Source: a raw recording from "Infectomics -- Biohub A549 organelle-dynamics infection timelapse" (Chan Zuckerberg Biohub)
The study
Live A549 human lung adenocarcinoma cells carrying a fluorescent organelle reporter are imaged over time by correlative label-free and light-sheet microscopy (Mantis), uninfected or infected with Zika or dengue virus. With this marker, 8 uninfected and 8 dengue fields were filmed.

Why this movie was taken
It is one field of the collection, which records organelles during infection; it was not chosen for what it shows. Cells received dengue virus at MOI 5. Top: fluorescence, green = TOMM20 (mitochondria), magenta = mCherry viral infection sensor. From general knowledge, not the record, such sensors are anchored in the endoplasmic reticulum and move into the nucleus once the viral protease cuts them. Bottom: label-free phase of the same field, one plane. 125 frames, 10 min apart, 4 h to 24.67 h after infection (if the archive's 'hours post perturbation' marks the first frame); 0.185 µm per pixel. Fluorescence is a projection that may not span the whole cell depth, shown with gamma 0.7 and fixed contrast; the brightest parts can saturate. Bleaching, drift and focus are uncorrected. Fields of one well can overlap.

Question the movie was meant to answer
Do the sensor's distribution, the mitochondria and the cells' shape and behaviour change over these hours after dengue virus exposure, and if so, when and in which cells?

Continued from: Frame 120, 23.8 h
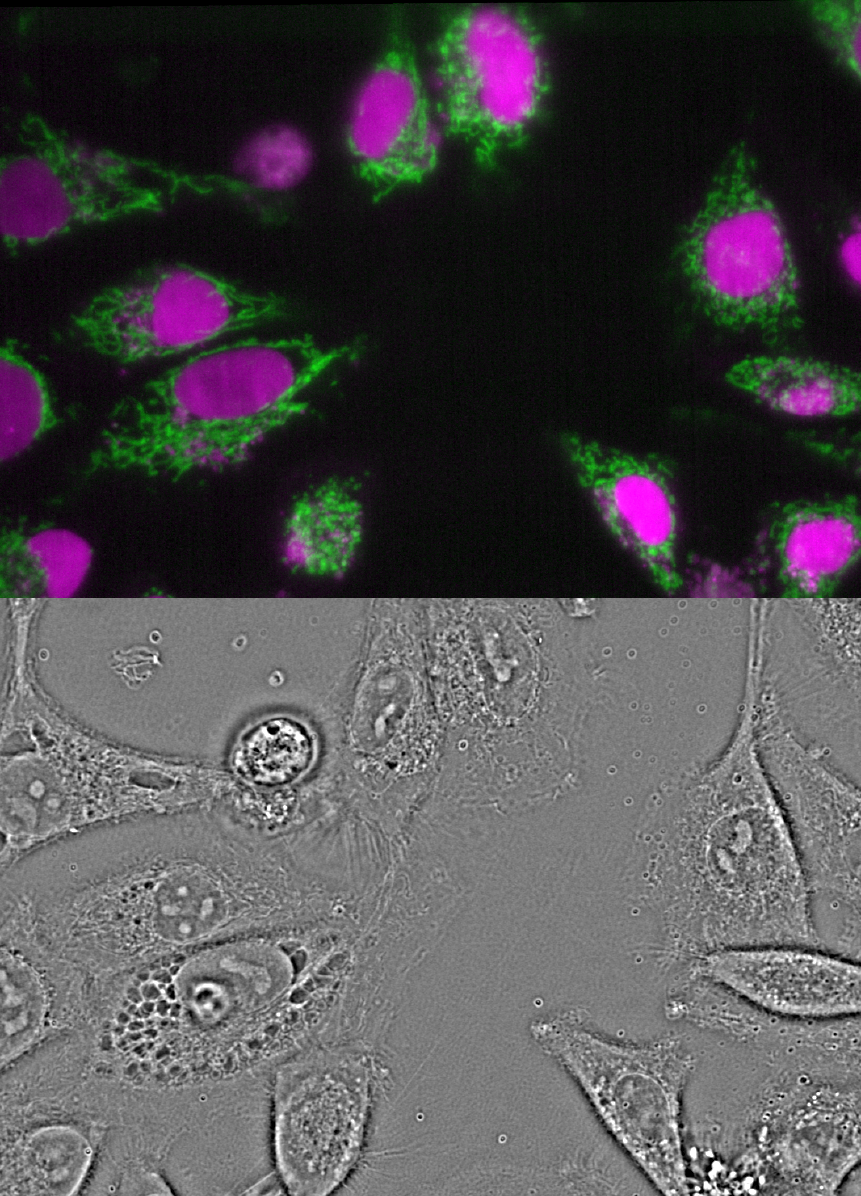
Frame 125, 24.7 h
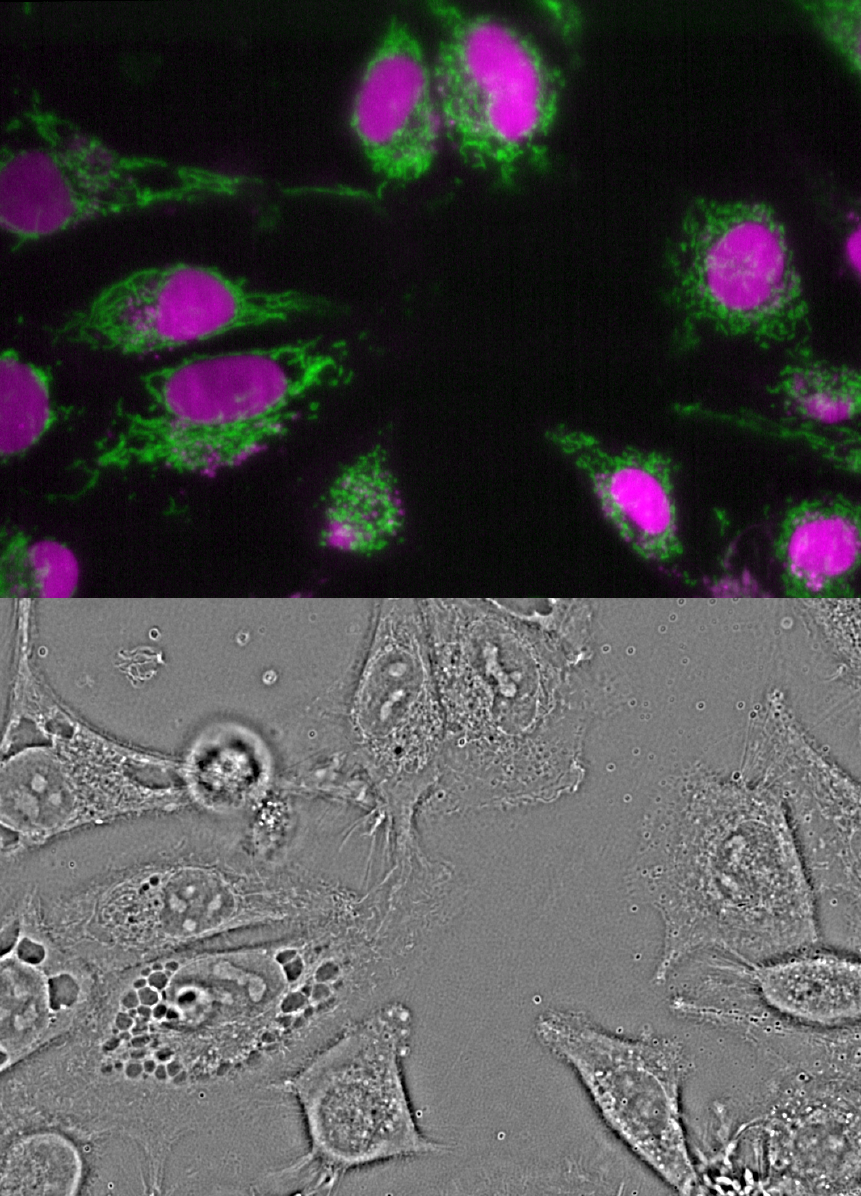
The lower central cell is alive. It respreads from about 24.2 h into an angular, adherent shape, keeping its punctate TOMM20 and small mCherry patch, but strong nuclear sensor does not return and no cleavage occurs. A nucleus turned out of the imaged depth beneath or above its organelles would explain this; a brief membrane rupture that resealed is the alternative.

Vacuolation spreads to the left-edge cell beside the central pair, where vacuoles appear by 24.0 h and enlarge around the nucleus. In the lower central-pair cell they become fewer and larger, probably by fusion. Both cells keep nuclear sensor and mostly tubular mitochondria.

The upper right cell loses its tail between 24.0 and 24.5 h and spreads. The corpse's mCherry fades as it defocuses, so movement could explain this.

At 24.7 h most cells remain sensor-rich, adherent and motile, so sensor redistribution precedes any uniform damage. In uninfected fields of the same experiment nuclei stay darker than the cytoplasm to the end, so the nuclear sensor here is very probably a response to infection.

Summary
Dengue translates its polyprotein at the ER, where the viral protease would cut the sensor and let mCherry enter the nucleus. At 4 h these A549 cells are spread, with tubular mitochondria and mostly cytoplasmic or punctate sensor. The uppermost cell's nucleus brightens from about 5 h; the central pair's roughly doubles by 6.7 h, then rises slowly; the right-hand pair's creeps up and then climbs steeply from about 8 h; and the lower-left cell's follows mainly after 9 h. By 12 h most cells have sensor-rich nuclei.

Cells keep crawling and dividing: cleavage occurs near 13.5, 15.3 and 17.8 h, after a very probable division at 10.5-10.8 h. Sensor floods each dividing cell, then re-enters the daughter nuclei, as expected of a soluble pool. Mitochondria shorten around division and otherwise follow cell shape. The uppermost cell blebs and dies between 18.5 and 18.7 h, and a lower-right-edge cell by 22.2 h, probably by apoptosis. Vacuoles fill the left-edge cell from 18.2 h and largely resolve by 21.7 h; others vacuolate from 22.5 h. Most cells remain adherent at 24.7 h.

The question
Sensor distribution clearly changes, with cell-specific timing. The typical nuclear-to-cytoplasmic mCherry ratio rises from about 0.8 at 4 h to about 2 by 11 h and stays high, except when nuclei break down in division or cells die. Three uninfected fields, all from one well, stay between about 0.4 and 0.75 throughout, and two other dengue fields of this well also rise. Reporter build-up, leaky release or time in culture alone therefore do not explain it, and infection is the likely cause. The timing resembles a similar ER-anchored reporter in U2OS cells, which moved from about 8 h while mock-infected cells showed no rise (PMC9640912), though the first rise here, near 5 h, is earlier. Cell thickness may still modify individual values, and no viral protein is stained.

Mitochondria show no infection-specific fragmentation: by a crude measure of connected length they shorten over the day in this field, but do so in uninfected fields too. The lower central cell's punctate network at 23.3-24.7 h is an unexplained exception. Behaviour changes late and in few cells: two deaths (18.7, 22.2 h) and vacuolation, while others migrate and divide. Blebbing corpses also appear in the other dengue fields of the well, whereas sampled frames of the uninfected fields show neither such deaths nor honeycomb vacuoles, so both are probably linked to infection, on limited numbers.

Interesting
First, vacuoles enlarge in cells that keep nuclear sensor and tubular mitochondria, and the left-edge cell largely reverses them. They could be swollen endolysosomes, macropinosomes or ER. I am confident of the reversal, not the source. In the lower central-pair cell they appear just as a refractile fragment rounds up against the nucleus, perhaps engulfed. Dextran uptake with LAMP1 and ER markers, in infected and uninfected cells, would distinguish the sources.

Second, cells with nuclear sensor still divide and yield sensor-positive daughters, so early infection probably does not stop the cell cycle, and viral replication sites may pass to both daughters. Division is certain, infection of each cell only probable. Tracking lineages, then staining NS3 and double-stranded RNA, would test this; an uncleavable sensor would show whether nuclear signal requires protease.

Third, the lower central cell's bright nuclear signal dwindles between 23.0 and 23.3 h, yet the cell respreads by 24.7 h. The nucleus turning out of the imaged depth or a transient membrane rupture are possible; my confidence is low. Three-dimensional imaging with a DNA dye and an impermeant dye could separate them.

